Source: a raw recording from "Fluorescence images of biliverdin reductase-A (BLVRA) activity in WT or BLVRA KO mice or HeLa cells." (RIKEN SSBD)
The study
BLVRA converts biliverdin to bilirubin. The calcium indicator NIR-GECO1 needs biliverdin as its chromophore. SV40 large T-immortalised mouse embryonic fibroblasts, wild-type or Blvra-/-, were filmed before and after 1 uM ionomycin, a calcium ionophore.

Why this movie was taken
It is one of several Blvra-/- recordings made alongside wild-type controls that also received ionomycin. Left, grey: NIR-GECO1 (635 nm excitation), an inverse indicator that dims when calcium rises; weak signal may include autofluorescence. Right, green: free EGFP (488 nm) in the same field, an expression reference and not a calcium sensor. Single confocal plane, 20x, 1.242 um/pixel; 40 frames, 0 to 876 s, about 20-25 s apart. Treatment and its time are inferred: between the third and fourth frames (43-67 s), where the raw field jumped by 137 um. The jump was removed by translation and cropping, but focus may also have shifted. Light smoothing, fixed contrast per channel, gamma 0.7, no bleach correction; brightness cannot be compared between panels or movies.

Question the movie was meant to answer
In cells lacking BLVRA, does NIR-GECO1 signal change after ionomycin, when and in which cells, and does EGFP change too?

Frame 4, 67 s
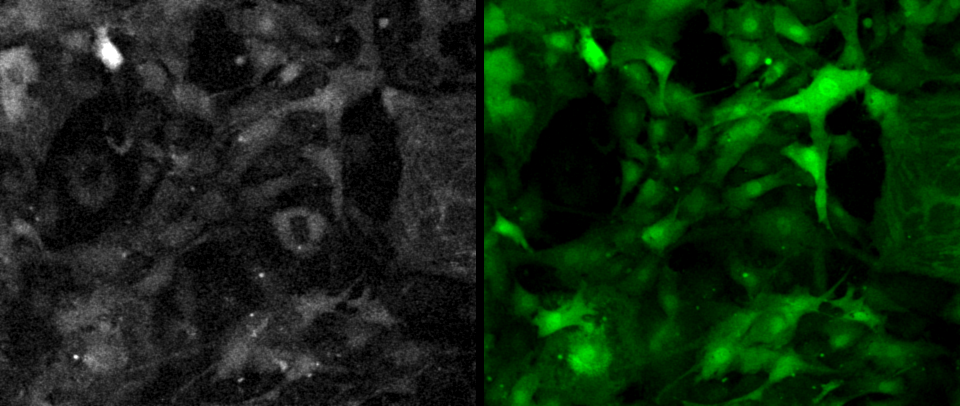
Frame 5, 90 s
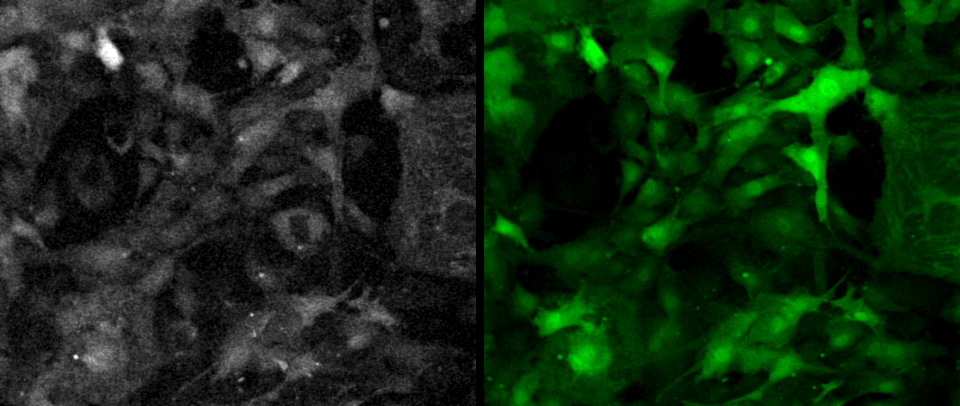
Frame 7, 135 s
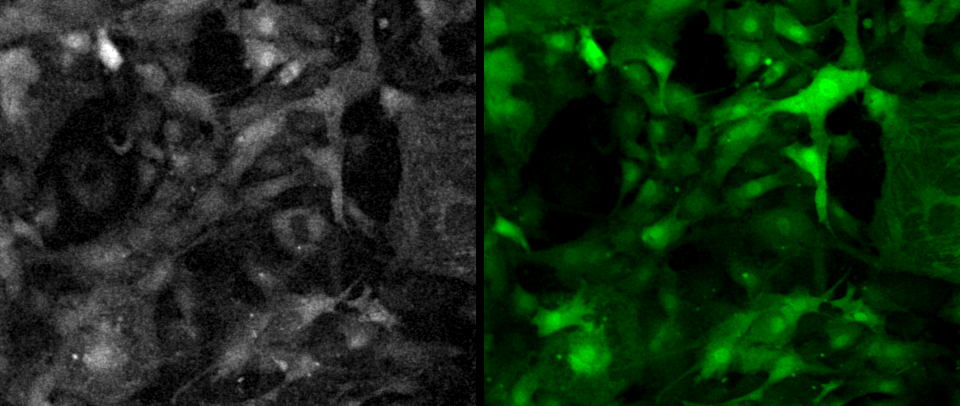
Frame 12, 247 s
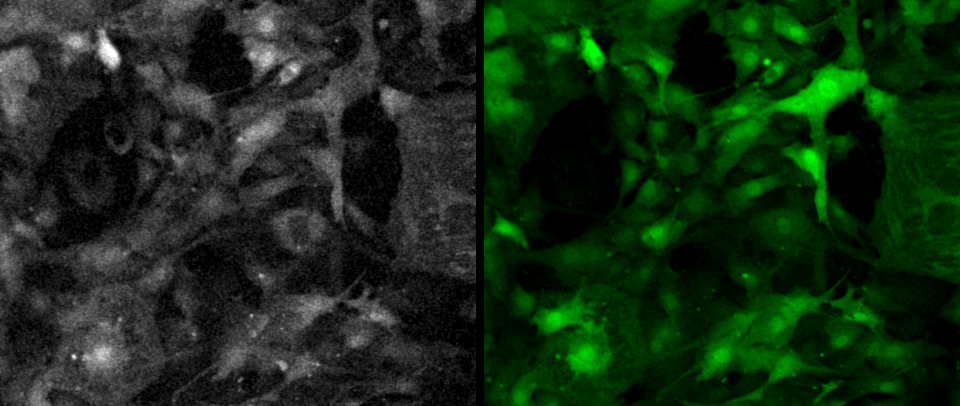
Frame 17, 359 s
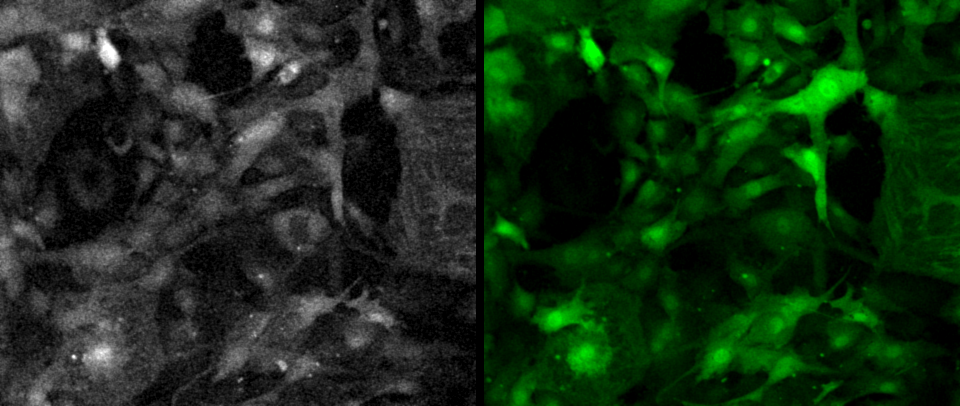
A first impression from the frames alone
Touching neighbours recover from the same ionophore on very different schedules. Seen: nearly all measurable cells dim in the same interval, yet upper-edge cells and the spindle regain much of their signal within minutes, the large branched cell's body stays near a quarter of its start, and the left-edge spindle, small triangular cell and compact lower-left cell recover only after roughly 250-300 s. EGFP is steady in most of them. Known: recovery under ionomycin depends on the balance of leak and removal. Inference: the spread may reflect pump abundance, mitochondrial uptake, surface-to-volume ratio, ionophore partitioning or damage. Late onset is more suggestive than slow rate, because it hints at a threshold or a delayed switch, such as pump activation or mitochondrial recovery.

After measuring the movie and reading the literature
Neighbouring cells clear ionophore-raised calcium at different speeds
After the same calcium-raising drug, mouse cells lying side by side dim together, but some recover within a minute or two, one barely recovers in 13 minutes, and 4 of 22 measured cell areas seem to wait about 3-5 minutes before starting, which could be a real delay or a sensor that cannot read the highest calcium levels.

The cause of what follows is untested: no calibration, second indicator, or pump, mitochondrial or ATP readout exists. What is seen is that Blvra-/- fibroblasts given ionomycin dim together between 43 and 67 s and recover on widely different schedules. After undoing display gamma, correcting drift and background, and dividing by EGFP, upper-edge cells recover with time constants of 36-73 s to about 0.8 of start, and the spindle beside the branched cell with 96 s to 0.67. The branched body stays at 0.30-0.35 throughout while EGFP holds. Drift is under one pixel and field EGFP is steady. The movie is a single plane with every frame kept, so projection or averaging did not make this; black clipping can shift floors, not stagger onsets.

Late onset is the stronger claim. It is clear in 4 of 22 hand-drawn areas: flat for about 170-300 s, then rising, with a delay model better than an exponential by 13-54 BIC units. All four survive area shifts, NIR alone and surround subtraction. The automatic scan found three of them, missed the left spindle and added one weak region. Three of the four sit in earlier-recovering surroundings. The triangular cell is not confirmed. Onsets are staggered, so no common event started them.

The spread repeats in 3 of 3 knockout movies. Late onset repeats less well: one convincing region in BVRAKO3, none above 100 s away from the edge in BVRAKO2. The two wild-type movies lose EGFP and do not recover, so they test nothing.

Is there a delayed switch? A saturable inverse sensor could hide a smooth calcium fall and mimic one; with a free floor this fits equally well. Against that, floors of about 0.3 are needed although another cell reaches 0.20, and a floor of 0.10-0.19 fits poorly in three of four. My supporting argument that deep dips recover least also failed: corrected correlations are 0.31, -0.60 and -0.05. I therefore favour saturation only modestly and give a true switch 17%. Expression may contribute: early recovery falls with EGFP in two of three movies.

The nearest paper opened, PMC10511041, compares before with 1 min and reports an approximately 50% drop; the passages read have no recovery course. New here is the per-cell recovery spread and the few late starters. Uneven calcium clearance between cells is expected from established knowledge; a chelator-defined floor or a low-affinity indicator would decide the late onset.

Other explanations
1. Genuine delayed switch in calcium removal after a real plateau. For: robust lag in 4 of 22 areas, staggered onsets, flat above the lowest level seen elsewhere, shared floor fails in three of four. Against: an equally good free-floor saturation fit; rare in sister movies; no mechanism readout. About 20% (the rest of the late-onset probability is mixed or undetermined).
2. Expression: buffering by indicator, or biliverdin limits. For: +100 s recovery falls with EGFP (rho -0.41, -0.32). Against: -0.21, not significant, in the third movie; the ratio also contains EGFP in its denominator. Contributor at most, about 15%.
3. Focus, drift, bleaching, shape change: under 5% for the late onsets. EGFP in the left spindle dips to 0.88 and returns, but its ratio and NIR alone give the same lag of 210 s. Late values of the compact cell are affected.
4. Insensitive light or overlap of cells in a single confocal plane: alters floors and plateaus and could underlie cell-specific floors; surround subtraction keeps the four lags.
5. Damage in the branched cell: it keeps EGFP for 876 s, so it is not leaky; sublethal injury untested.
6. Chromophore reloading instead of calcium: no baseline drift over 43 s; not excluded for slow late creep.

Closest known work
Nearest opened: PMC10511041 (passages): same cells, drug and indicator; only before against 1 min. What is left as new: the per-cell recovery spread and the late onset in 4 of 22 areas.
PMC4356846 (opened, passages): a PMCA4 mutation in SH-SY5Y cells raises the calcium surge and steady level; decay half-time did not differ, population fura-2. Pump state shapes calcium; no staggered onsets in neighbours.
PMC9913253 (opened, passages): ionomycin gives a sharp, sustained rise over 300 s in a breast cancer line, plate-reader average; no single-cell recovery.
PMC7723245 (opened, passages): NIR-GECO calibration with ionomycin and EGTA, the missing control here.
Abstracts only: PMC4630588, PMC5138832 (calmodulin indicators distort fast calcium time courses), PMC5761718 (PMCA under overload), PMC11234650 (PMCA limits bulk calcium). The searches found no paper on late-onset single-cell recovery under ionomycin in fibroblasts; 10 searches of titles and abstracts are not exhaustive.

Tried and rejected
- Common trigger (second addition, mixing): onsets spread over about 235-365 s and EGFP has no field-wide step.
- Collapse onto one time course after background and EGFP correction: fails.
- Shared sensor floor of 0.10-0.19 with smooth decline: poor in three of four late areas.
- Late onset from area choice, EGFP division or neighbour light: lag survives in 4 of 4.
- Dip depth as predictor of recovery: withdrawn; sign inconsistent once the shared value is removed.
- Retraction as cause of the compact cell's onset: EGFP brightening follows it.
- Processing: frames are the full series, single plane, no projection or time averaging. Fixed contrast, gamma (undone) and 0.7 px smoothing act on all cells alike and cannot stagger onsets. Clipping at black and unknown offset can change floors and plateaus; saturation at white is about 0.2% of baseline pixels. The crop cannot create lags.
- Wild-type comparison: medians go 0.26 to 0.02 and 0.13 to 0.05, late EGFP 0.19 and 0.44 of start, with retraction in WT3 and a focus step in WT2. Confounded by density, focus and cell loss; no genotype claim.
- Automatic regions are superpixels, not segmented cells, and not independent; counts shift slightly with the fitting grid. Null false positives were 0 of 171.

